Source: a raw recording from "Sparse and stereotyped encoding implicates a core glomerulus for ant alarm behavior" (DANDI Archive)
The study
The authors image odour-evoked calcium in the antennal lobe, the first smell centre of the brain, of living clonal raider ants (Ooceraea biroi). They give alarm pheromones, general odorants or paraffin oil (negative control) to ask how alarm pheromones are represented across glomeruli and how alike this is between individuals.

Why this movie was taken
It is one of many recordings across ants, odours and concentrations, here the alarm pheromone 4-methyl-3-heptanol at 12%, given from 2.3 to 7.3 s. The ant is a worker 98-104 days into adulthood, expressing GCaMP6s in olfactory sensory neurons (ObirOrco-QF2, 15xQUAS-GCaMP6s; ie1-DsRed also present). Right antennal lobe; up is lateral, right is anterior, though the picture may be rotated or mirrored. Left panel: fluorescence, dim planes brightened. Right panel: largest dF/F among planes over the first two volumes, black 0% or less to white +150%; falls are not shown, and movement or depth drift can cause speckle, patches or bright edges. Two-photon maximum projection of 8 planes, 15 µm apart (35-140 µm deep), so depth is lost. Sideways shifts were corrected per plane, bleaching was not. 40 volumes at 0.83 per second, 0-47.18 s; 0.385 µm per pixel.

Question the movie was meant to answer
Does calcium in the sensory axons change around the odour, and if so where, when and for how long?

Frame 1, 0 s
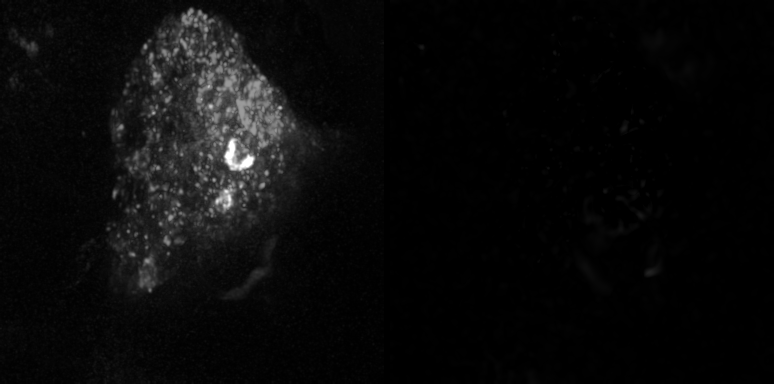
The antennal lobe is the ant's first smell centre, where axons of olfactory sensory neurons arrive from the antenna and sort into glomeruli. In insects generally, axons expressing the same odorant receptor converge on one glomerulus. An odour that opens those receptor–Orco channels makes the neurons fire, and calcium enters their terminals, driving transmitter release onto projection neurons and local interneurons. Ants have hundreds of glomeruli, so the question here is whether an alarm pheromone recruits a few of these channels or many.

The lobe is now at rest, 2.3 s before 4-methyl-3-heptanol arrives. GCaMP6s in the sensory axons outlines a densely packed neuropil of small bright patches, probably glomeruli and parts of glomeruli overlapping in projection. One curved structure and a smaller patch medial to it are far brighter than the rest; they could be terminals with high resting calcium, more indicator or denser axons, and resting brightness cannot separate these or predict responsiveness. The dF/F map is almost empty, with only faint flecks, as expected because this volume is part of the baseline. Those flecks probably reflect noise or slight movement, so no calcium response is evident yet.

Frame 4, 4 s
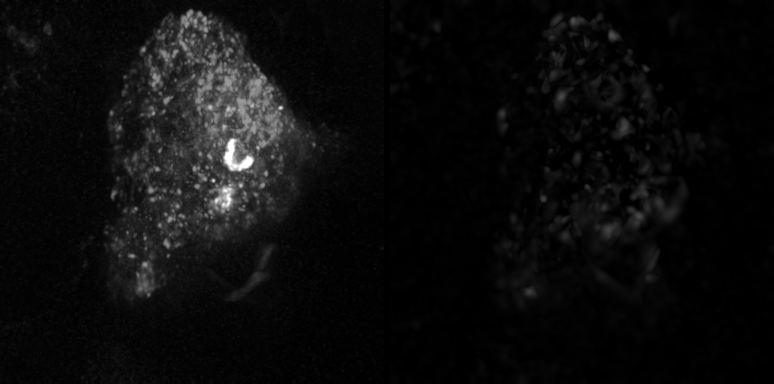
The sensory axons have now had just over a second of 4-methyl-3-heptanol, but no clear glomerular calcium response has emerged. Weak dF/F flecks appear across the whole lobe around odour onset and many persist, while the curved strand outside the neuropil also shifts and lights up in the map. A strand lying outside the glomeruli should not follow receptor activation, so brain movement or a small change in depth probably explains much of this speckle. What set off the movement is unclear; the ant reacting to the odour is only one possibility.

The best candidate for a real response is the anteromedial lobe: broader patches strengthen there in the latest volume, and the bright medial terminals look fuller. Odour-driven firing could be starting to load these axons with calcium, but a shift in depth could also bring other glomeruli into view. A true response should grow within fixed, glomerulus-sized territories, and it may still be to come: the same lab used the first five volumes as baseline in this species because responses were typically detected later (PMC11265976). The very bright curved structure shows no clear rise.

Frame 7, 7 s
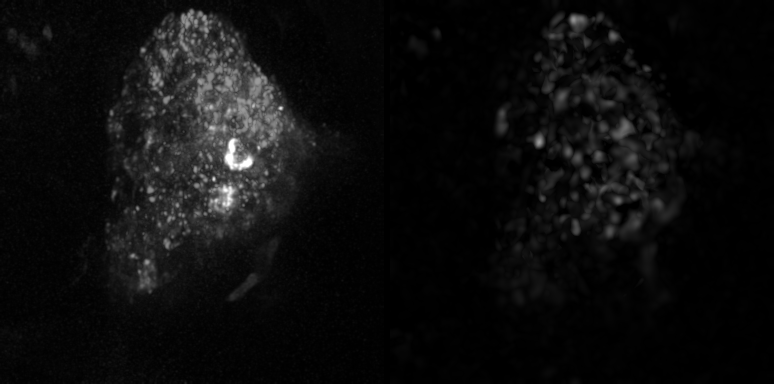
A small subset of sensory axons is probably firing near the end of the 4-methyl-3-heptanol pulse. One compact spot in the posterior half of the lobe, about 4 µm across and so a small glomerulus or part of one, is dark at 5 s, rises by about 70% at 6 s and nearly 80% at 7 s, and holds its place. Its terminals roughly double in fluorescence while the rest of the lobe hardly changes between 5 and 6 s, so calcium entry explains the rise better than movement. A start more than 3 s after odour onset is not unusually late: in the same lab's recordings of this species, responses typically came after the first five volumes (PMC11265976). One trial cannot say whether the odour caused it.

Other patches are harder to trust. Those in the central-anterior lobe, at the posterior edge and at the lateral tip appeared with the speckle around 2 s and strengthen along with much of the lobe. The spread of weak patches at 7 s brings back the hazy anteromedial rim, which had faded at 5 and 6 s, and one arm of the strand outside the neuropil has dimmed, so the tissue is probably still shifting in depth. That fading also weakens my earlier anteromedial candidate. The very bright curved structure still shows no clear rise.

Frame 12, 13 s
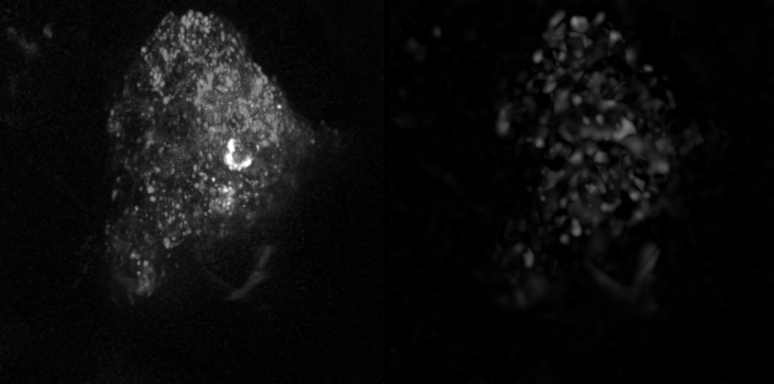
The posterior spot now behaves like a calcium transient: its sensory axons peak at about +85% at 8 s, just after 4-methyl-3-heptanol ends, fall to about +60% by 10 s and are still near +50% at 13 s. Firing probably fell as the odour cleared, letting the terminals pump calcium out while GCaMP6s slowly released it. The spot keeps its place and declines gradually while tissue elsewhere comes and goes, which movement would not easily produce. A single trial still cannot show that the odour caused it.

The central-anterior and posterior-edge patches do not follow this course. Both were present by odour onset and persist about 6 s after the odour, varying with the lobe as a whole, so a lasting depth offset is likelier than odour-driven calcium, although prolonged firing cannot be excluded.

The tissue is still moving. The strand outside the neuropil appears as a V at 8 s, fades at 10 and 11 s, and returns at 12 and 13 s; a diffuse medial patch appears with it at 8 and 12 s. The new central band and spot near the medial-posterior tip at 13 s are therefore doubtful. The brightest curved structure shows no clear rise.

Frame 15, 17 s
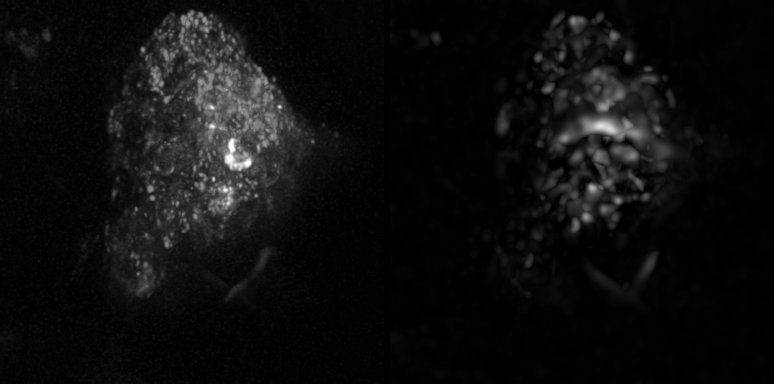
The brain probably makes another, larger shift in depth here, rather than the sensory axons firing anew about 10 s after 4-methyl-3-heptanol ended. The map changes little at 15 s, patches strengthen at 16 s, and by 17 s a smooth arc brightens abruptly across the central lobe, just lateral to the brightest curved structure. That arc spans many glomeruli without respecting their borders, and fluorescence shows no equally strong band, only a few small bright points nearby. Brighter neuropil moving into a dim plane would give such a large relative rise.

The strand outside the neuropil supports this: its V nearly vanishes from the map at 15 s, then returns at 16 and 17 s, with its outline altered. Delayed activity in a shared axon layer is possible, but would not explain the strand. The arc lies where the doubtful band appeared at 13 s. The posterior-edge patch persists, again favouring a lasting offset, while the spot near the medial-posterior tip fades by 17 s.

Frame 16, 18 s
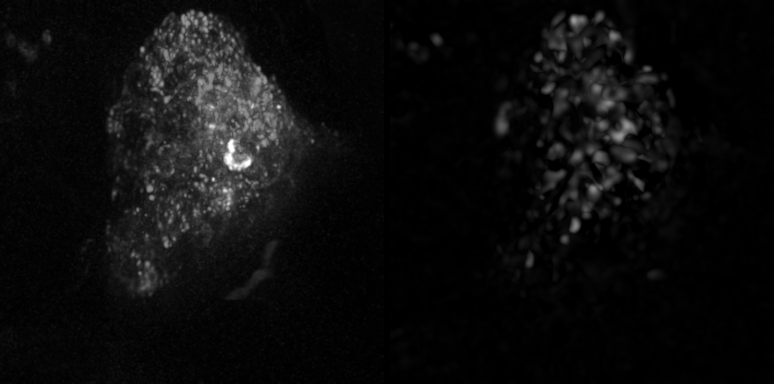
The shared rise across the central lobe ends within a single volume, which is better explained by the brain settling back in depth than by sensory axons clearing calcium. The smooth arc of 17 s is gone 1.2 s later, leaving smaller, irregular patches. By contrast, the posterior candidate response took several seconds to fade, as is more usual for GCaMP6s, which releases calcium slowly.

The strand outside the neuropil changes too: its V leaves the dF/F map, and in fluorescence one arm fades while the other looks kinked. Since this strand lies outside the glomeruli, its change at the same moment points to tissue movement. A brief burst of firing shared by many axons remains possible but unlikely.

The return is incomplete. The posterior-edge patch and several central patches hold their places, and a brighter patch remains just anterior to the centre, where the arc had covered it. These more probably reflect a lasting offset than continued odour-driven firing. The brightest curved structure again shows no clear rise.

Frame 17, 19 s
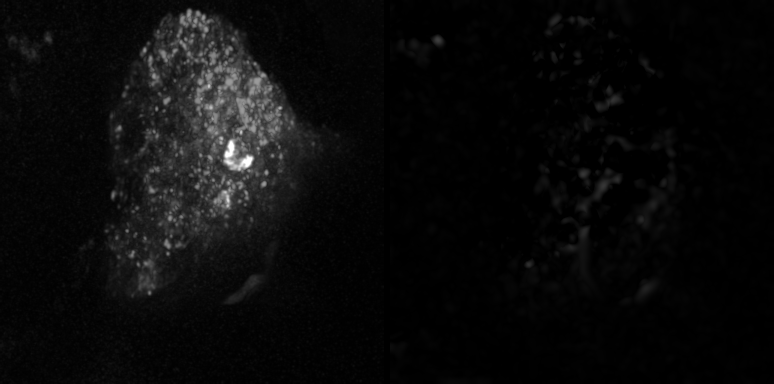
The brain has probably returned close to its resting depth, because nearly all the raised signal in the lobe disappears within one volume. The posterior-edge patch, which had held its place since 4 s, goes dark together with the bright patches anterior to the centre. Calcium clearance and slow GCaMP6s decay should leave a graded tail, and unrelated glomeruli would be unlikely to finish at the same instant.

Fluorescence agrees: the lobe remains well labelled, and the brightest curved structure looks fuller without rising in the map, as expected if it is back near its baseline view. The strand outside the neuropil also changes shape again, leaving mainly its medial arm.

I earlier called the offset lasting; it now looks reversible, and sustained odour-driven firing becomes unlikely for those patches. The posterior transient is a different case: it had already faded gradually to about a quarter of its peak by 18 s, and this return to rest removes only its last remnant. Because the map hides falls, its darkness does not show that axons are silent.

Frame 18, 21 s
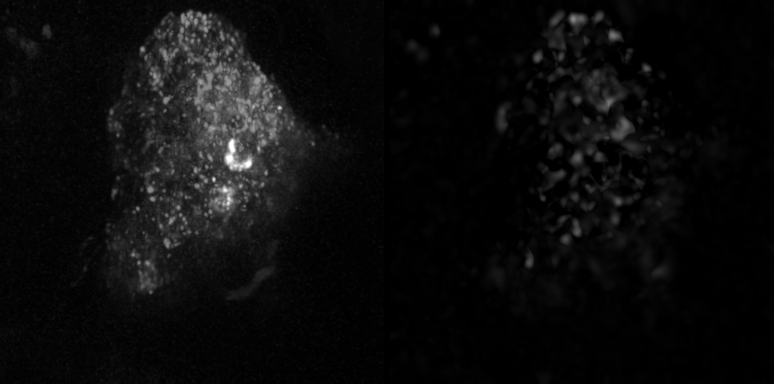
The brain has most likely slipped out of its resting depth again, because raised signal returns across the whole lobe within one volume, about 13 s after 4-methyl-3-heptanol ended. The posterior-edge patch that went dark at 19 s reappears in the same place, along with broad patches in the central-anterior lobe and many small spots from the lateral tip to the medial half. Sensory axons of so many glomeruli would be unlikely to fire together again without an odour, although spontaneous activity cannot be fully excluded.

Fluorescence supports movement: the brightest curved structure looks slightly thinner, and the strand outside the neuropil becomes a longer, fainter arc.

The posterior-edge patch's disappearance and return strengthen the idea that the brain moves back and forth between similar positions, exposing the same terminals each time. My earlier description of a return to resting depth holds only for that moment. The posterior spot that brightened during the odour does not return with these patches, so shifting depth does not simply switch it on and off as it does them. No new odour response is evident.

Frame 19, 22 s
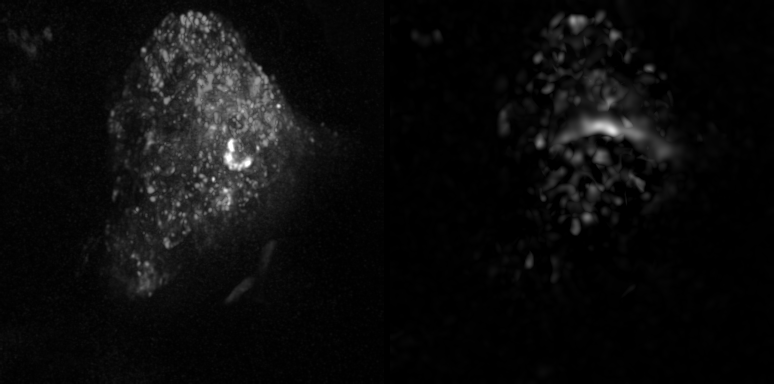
The brain has probably moved briefly into the displaced position it held at 17 s, because the same smooth arc returns across the central lobe about 14 s after 4-methyl-3-heptanol ended. The arc again lies just lateral to the brightest curved structure, spans many glomeruli and has a sharp medial edge but a hazy lateral one. That resembles a curved neuropil boundary sliding through a dim optical plane more than calcium entering terminals that share a receptor. Fluorescence again contains no matching bright band.

The strand outside the neuropil also changes, from a long faint arc into two separate pieces, and its patch in the dF/F map nearly vanishes. Its change at the same moment favours movement, perhaps driven by muscle or body-fluid pressure, though neither is visible here. Repeated spontaneous firing in a shared axon layer remains possible.

A quieter event is probably neural. The posterior spot relights in the very place it held at 6-18 s, to about +60%, with brighter terminals in fluorescence. It was dark one volume earlier although most of the lobe was already displaced, so its axons may be firing again, too late to be a direct odour response. The posterior-edge patch weakens but stays, and many medial spots hold their places.

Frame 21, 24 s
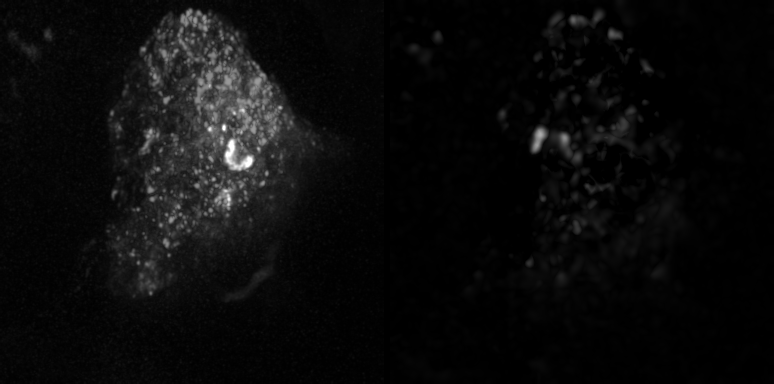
The posterior sensory terminals that brightened during the odour probably fire a second time, about 16 s after 4-methyl-3-heptanol ended and so most likely spontaneously. The spot, already relit at 22 s, climbs to about +115% at 23 s in its old place, above its first peak, with a clear counterpart in fluorescence. At 24 s it becomes an elongated patch with a second one just anterior to it. The lobe's view at 24 s closely resembles that at 19 s, when this region was dark, so depth alone does not explain the brightness; the changed outline probably shows more of the active terminals from another depth.

The rest of the lobe goes the other way, which favours movement. The central arc collapses to a short remnant by 23 s and is only a trace at 24 s, too quickly for calcium clearance and GCaMP6s decay to be a likely cause. Most of the scattered patches dim by 24 s, including the posterior-edge one, while the strand outside the neuropil changes from two pieces to one long, faint arc, much as at 21 s. The brightest curved structure still shows no rise.

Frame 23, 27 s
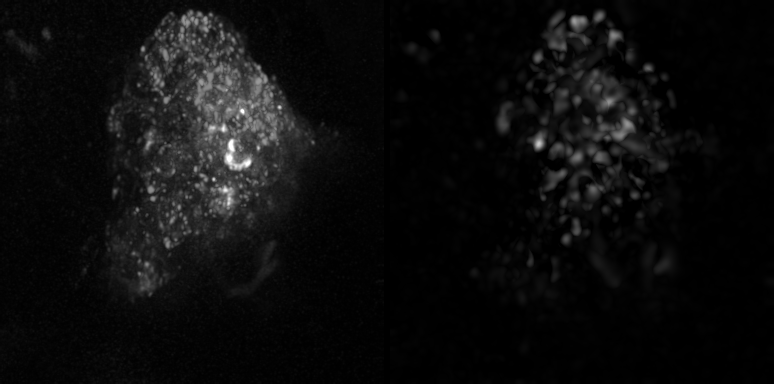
The brain has most likely slid back into its displaced position, because weak rises return across almost the whole lobe about 19 s after 4-methyl-3-heptanol ended. Patches begin to strengthen at 25 s and by 27 s fill the lobe from its lateral tip to its medial half, with the posterior-edge patch back in its old place. This rise takes two volumes, slow enough for calcium to build up in firing axons, so its timing alone does not exclude activity. However, the strand outside the neuropil changes from one long arc to a bent form, and two separate streaks appear there in the dF/F map, which receptor activation would not explain.

The active posterior terminals do not follow this lobe-wide change. Their spot becomes compact again in its old place and stays near +100% at both 25 and 27 s, as slowly cleared calcium should, while its anterior neighbour fades. The change in outline probably comes from the shift in depth, and the lasting brightness from calcium. The brightest curved structure again shows no clear rise.

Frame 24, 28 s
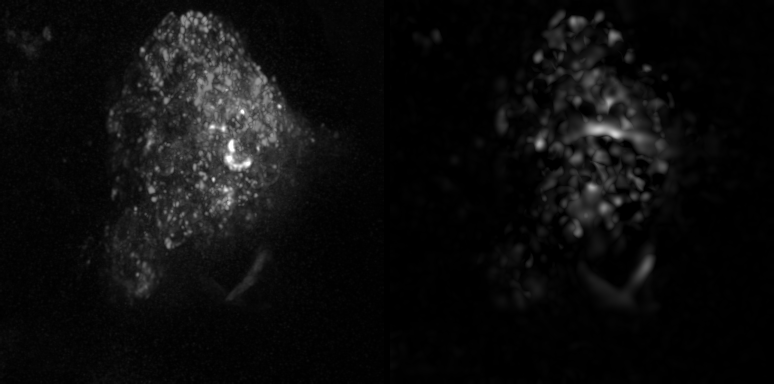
The brain has probably shifted again into the position that exposes the central arc, now for a third time and about 21 s after 4-methyl-3-heptanol ended. The arc appears within one volume, just lateral to the brightest curved structure, with the same sharp medial and hazy lateral edges, and again without an equally strong band in fluorescence. Its returns at about 17, 22 and 28 s hint at a recurring movement, perhaps muscular or from body-fluid pumping, but three events cannot establish a rhythm. Repeated bursts in a shared axon layer would look similar in timing.

The strand outside the neuropil again favours movement: its separate streaks join into a strong V in the dF/F map. A diffuse medial patch appears alongside, as at 8 and 12 s, so those terminals probably come into view with the strand rather than fire. The posterior-edge patch and many small spots stay put. The active posterior spot only dims a little, to about +85%, continuing its own slow decline as the arc comes and so behaving like calcium rather than movement. The brightest curved structure shows no clear rise.

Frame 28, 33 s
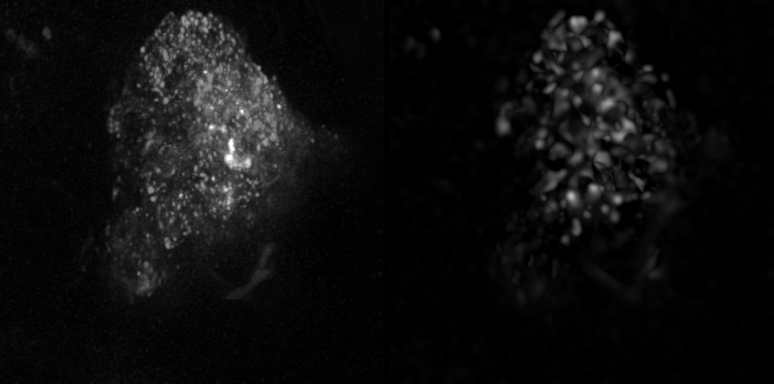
The brain probably makes another brief movement about 24 s after 4-methyl-3-heptanol ended, exposing the central arc for a fourth time. The arc is gone by 29 s, returns at 31 s with nearly the same shape and is lost again at 33 s, too quickly for ordinary GCaMP6s decay. The uneven gaps between its appearances weaken the idea of a fixed rhythm.

My earlier link between the arc and the strand outside the neuropil was too simple: the strand's V persists at 29 and 30 s without the arc. Because the planes are scanned in turn, a short twitch could affect one plane and spare another; repeated bursts in a shared axon layer also remain possible.

By 33 s the V is weak and broken and the diffuse medial patch has faded with it, supporting their common movement. Through all this the posterior spot falls smoothly from about +80% to +55%, the graded decline expected of calcium clearing after a burst. A compact medial spot brightens and the posterior-edge patch strengthens at 33 s, but neither is a convincing delayed odour response. The brightest curved structure shows no clear rise.

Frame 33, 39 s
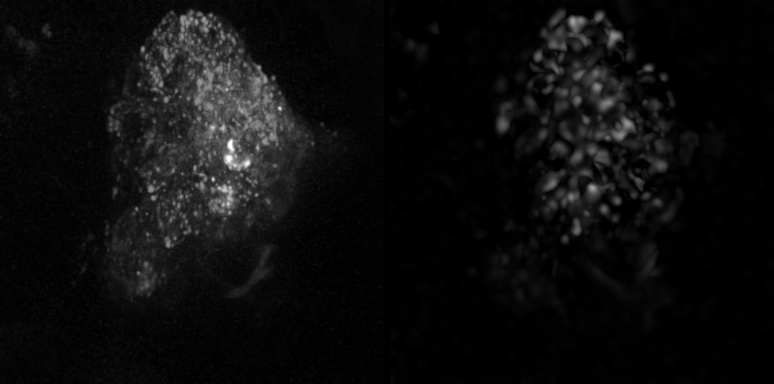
The brain now probably combines a lasting displacement with brief twitches, and the sensory axons give no convincing new odour response 27-32 s after 4-methyl-3-heptanol ended. The smooth central arc returns for a fifth time at 34 s and is gone by 35 s; only a weak band appears there at 38 s. Meanwhile, most small patches across the lobe keep their places and much of their strength, as expected if the neuropil stays offset from its baseline depth. Sustained activity in many glomeruli could also hold such a pattern, but would have to begin long after the odour.

The posterior spot alone keeps fading, from about +45% at 34 s to +15% at 39 s. With a half-time near 6 s since its second peak, this looks like calcium clearing rather than terminals sliding out of view.

The compact medial spot dims at 35 s, recovers at 36 s and fades again by 39 s, swings too fast for ordinary GCaMP6s decay. The strand outside the neuropil is also unsteady: its V nearly vanishes at 36 s, strengthens at 38 s with only that weak central band, and fades again at 39 s. This again suggests that twitches affect planes unequally. The brightest curved structure shows no clear rise.

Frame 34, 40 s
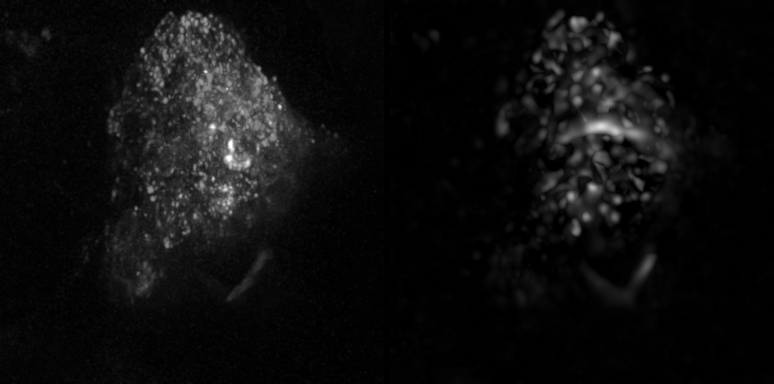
The brain probably twitches again, exposing the central arc for a sixth time about 33 s after 4-methyl-3-heptanol ended. The arc reaches full strength within one volume, where only separate patches lay at 39 s, and it keeps its sharp medial and hazy lateral edges. In fluorescence, a small bright point appears beneath its crest, but no matching band, so labelled terminals moving into a dim plane still explain it better than many glomeruli firing together.

The strand outside the neuropil moves at the same moment: it straightens in fluorescence and its V returns to the dF/F map. Recent gaps between arcs are near 3 or 6 s, which could reflect a recurring muscular or pumping movement sampled too slowly, but this is a guess.

The posterior-edge patch and most medial spots keep their places, as expected if the lasting offset continues beneath the twitch. The brightest curved structure barely changes, with no clear rise.

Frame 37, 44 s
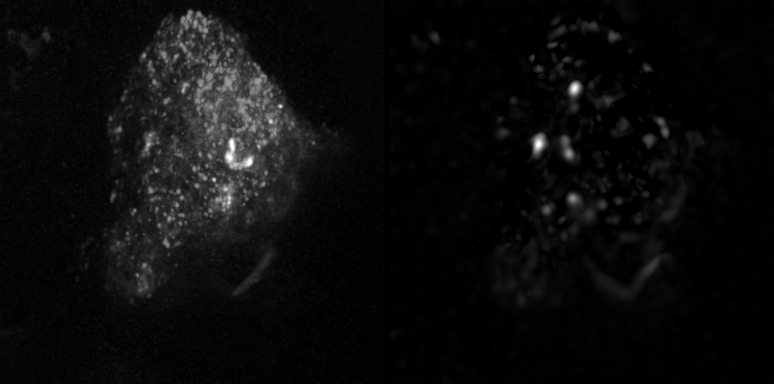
Two small groups of sensory terminals probably fire spontaneously about 34-36 s after 4-methyl-3-heptanol ended, while the brain settles back toward its resting depth. A compact spot in the lateral half, weak at 41 s, brightens strongly to nearly +150% at 42 s, when the neuropil is still displaced. It keeps its place and most of its strength at 44 s, although the central arc and most patches, including the posterior-edge one, have gone or dimmed. Surviving that shift favours calcium in its sensory axons over a depth artefact.

At 44 s the posterior spot lights up for a third time, from about +10% to +130%, in the same place as at 6 and 23 s, and its fluorescence roughly doubles. A weaker patch just anterior to it makes a pair like that at 24 s. The similarly dark map at 19 s lacked both, so a return toward rest does not by itself reveal them, although the strand outside the neuropil still changes shape and movement may set the outline. With two bursts long after the odour, these axons evidently can brighten without it, so the first burst need not have been a response to it.

The arc lasted through 42 s, so this displacement was no brief twitch.

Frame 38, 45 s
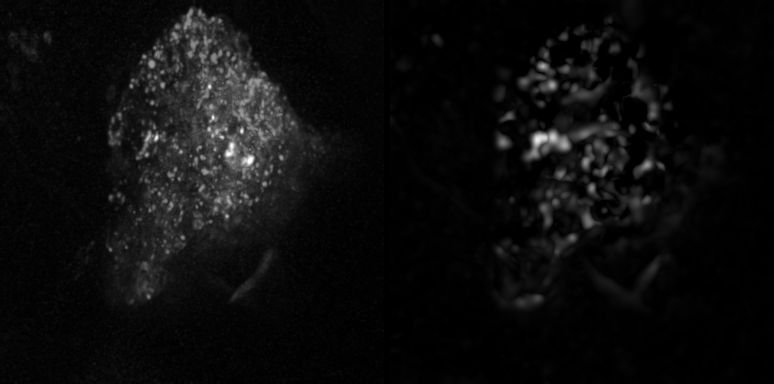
The antennal lobe has most likely moved abruptly into a new position, about 38 s after 4-methyl-3-heptanol ended, exposing a different set of sensory terminals. Fluorescence itself shows new anatomy: the brightest curved structure breaks from a hook into separate blobs, and the surrounding pattern of puncta is rearranged, the largest change of the recording so far. Calcium alone would change the brightness of terminals, not their layout. The dF/F map changes with it, as irregular patches and narrow bands appear from the lateral half to the medial-posterior tip.

The lateral spot loses most of its signal within one volume, too quickly for ordinary GCaMP6s decay, so its axons probably left the optical plane; that says nothing against their having fired. The posterior pair gives way to a lumpy cluster, also visible in fluorescence. One lobe of the cluster occupies the place of the posterior spot and stays above +100%, so the firing there probably continues, while the cluster's new outline comes at least partly from the movement.

The strand outside the neuropil barely changes, so its steadiness does not guarantee a still lobe.

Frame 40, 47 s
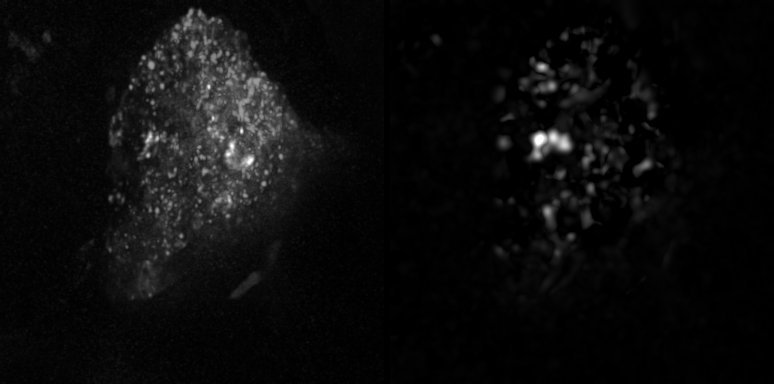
The posterior sensory terminals probably keep firing as the recording ends, about 40 s after 4-methyl-3-heptanol ended, while the lobe stays mostly in its new position. The cluster strengthens at 46 s and again at 47 s, reaching the top of the map's range, as its calcium builds up over several volumes. Streaks at the medial-posterior tip and along the anterior edge appear at 46 s and then largely go with the central bands. The outer strand's V almost vanishes from the map and the brightest curved structure is a partial ring again, so the tissue is still moving slightly. The cluster keeps its lobed outline through this and is also visible in fluorescence, which favours local calcium, although the new depth probably sets how much of the active group is seen.

It comes too late for a direct odour response. Across the recording, the posterior spot brightened at 6-18 s, 22-39 s and from 44 s, in one place and mostly independently of the rest of the lobe. Only the first episode fits the odour's timing, and since the others needed no odour, it may be a coincidence. Weak responses could be hidden by movement, so this trial does not show that the axons ignored the pheromone.

